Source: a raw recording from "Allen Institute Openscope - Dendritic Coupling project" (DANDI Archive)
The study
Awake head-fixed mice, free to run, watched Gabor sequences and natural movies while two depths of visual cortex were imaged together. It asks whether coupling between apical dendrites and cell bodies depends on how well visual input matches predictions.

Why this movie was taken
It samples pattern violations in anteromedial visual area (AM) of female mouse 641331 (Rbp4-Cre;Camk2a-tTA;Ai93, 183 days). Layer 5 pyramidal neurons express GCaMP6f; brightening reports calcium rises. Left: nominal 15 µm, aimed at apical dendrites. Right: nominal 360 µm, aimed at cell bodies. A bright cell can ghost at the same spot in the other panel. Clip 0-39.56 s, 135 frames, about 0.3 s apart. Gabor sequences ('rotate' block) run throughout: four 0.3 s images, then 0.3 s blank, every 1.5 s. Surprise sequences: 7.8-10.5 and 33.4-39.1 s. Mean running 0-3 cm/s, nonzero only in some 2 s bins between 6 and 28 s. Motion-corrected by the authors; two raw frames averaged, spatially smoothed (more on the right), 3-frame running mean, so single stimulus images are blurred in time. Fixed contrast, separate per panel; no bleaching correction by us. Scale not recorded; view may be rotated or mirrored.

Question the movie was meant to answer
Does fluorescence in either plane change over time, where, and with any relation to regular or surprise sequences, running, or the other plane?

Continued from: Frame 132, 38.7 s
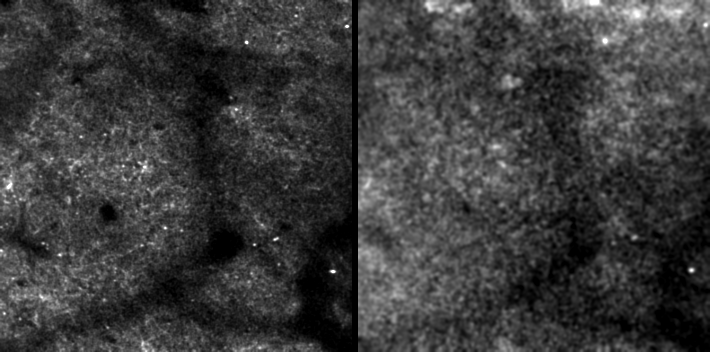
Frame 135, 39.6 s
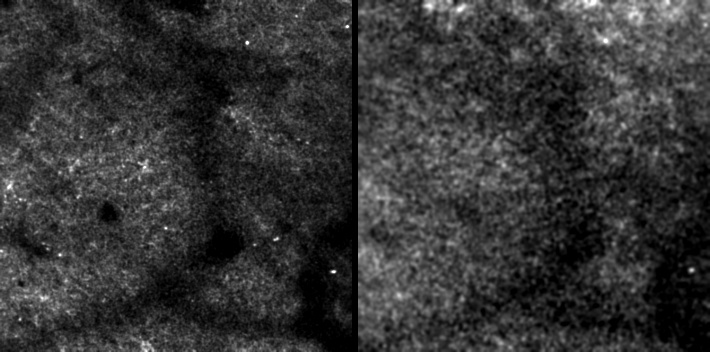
The deep layer 5 compartment beside the central vessel's shadow, probably a cell body, loses its signal quickly: bright at 38.7 s, about a third as strong at 39.0 s and indistinct by 39.3 s. With the three-frame mean, this fits a calcium transient of about half a second after brief firing. The superficial points that stood out during the last rise fade over the same time, as the neuropil of both planes dims together by 39.3 s. Because the whole field falls, their joint loss needs no change of focus, and it does not weaken the reading of the deep patch as firing.

The upper central deep point also fades while the superficial cluster persists, though dimmer. The last frame's coarser grain reflects less averaging.

Surprise ends at about 39.1 s, but one such coincidence is no evidence of a stimulus effect. The second, longer run of surprise sequences held fewer local transients than regular sequences did, whereas the first held more, so the clip shows no consistent response to surprise. One deep site and two superficial sites were active together twice, which is suggestive of tuft–soma coupling but does not establish it, and nothing links activity to running.

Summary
Layer 5 pyramidal neurons receive sensory drive near their deep cell bodies and feedback on layer 1 tufts. In other work, back-propagating spikes and dendritic calcium spikes link these compartments. Here, GCaMP6f showed sparse, local transients on a neuropil signal that rose and fell by roughly 4%, nearly in step in both planes, every two to four seconds.

Compact deep sites, probably cell bodies or thick dendrites, brightened at different times, several of them repeatedly: one at 1.2, 14.2 and 26.0 s, one at 7.7, 18–20 and weakly at 25 s, and one at about 3.0, 4.4 and 10.6 s. Two showed as rings (4.4 and 8.6 s), the outline of a cell body. Superficial processes, probably tuft dendrites, lit around 7.4–7.7, 10–13 and 18.0–18.6 s; two long branches did so at 26.6–27.5 s and two thin ones at 32.5–33.1 s.

Lateral position and most of the fine neuropil pattern stayed constant. Small focus changes are possible near 11.2 and 18.3 s, but large axial shifts are not supported. Activity was densest around 10–12 s and sparse after 31 s.

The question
Yes, fluorescence changes in both planes, locally and field-wide: compare 0.0 with 10.6 s, when central superficial segments and a broad deep site are bright, and 19.5 s, when they are not. The field-wide swing shows no clear 1.5 s sequence rhythm; shared input is plausible, but changes in illumination or blood flow are not excluded.

Surprise has no consistent effect. Transients began about twice as often in the first surprise period as in regular sequences, but less often in the second: superficially about half as often, and with only one sizeable deep event. The field-wide rise at the second onset resembled many others. Running was slow and coarsely scored; the first surprise period overlapped it until 10 s, and events also occurred without it (before 6 s, at 18–20 s and after 28 s), so no link is shown. Matched deep streaks are probably ghosts. One deep site and two displaced superficial sites were active together twice (2.4–3.2 and 29.5–30.1 s); this is a candidate for coupling, not proof.

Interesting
First, that trio may be the soma and tuft branches of one layer 5 cell. In V1 layer 5 neurons, almost all tuft events were also seen in the soma, while about 40% of somatic events faded before the tuft [PMC6974354]. Here most deep sites fired with no superficial match, as such asymmetry would allow, but their tufts may lie outside the view. Confidence is low to moderate with two events; tracing the dendrite and recording for longer would test it.

Second, the beaded row beside the central vessel lit as one unit at 1.2, 4.4, 11.2 and 28.6 s, the last time rising within about 0.6 s and fading over three. It may be a layer 5 axon with boutons; layer 5 axons do project to layer 1, in motor cortex for example [PMC6086213]. The plane aimed at dendrites would then also sample axonal output. Confidence is moderate that it is calcium in one process, lower that it is an axon; a z-stack and a presynaptic marker would test it.

Third, the shared neuropil swing was larger here, and slower than the stimulus, than in four other recordings from the same project, including two of this mouse. It could reflect a synchronised, quiet cortical state. Confidence is low; pupil, field-potential and laser-power records would separate the causes.

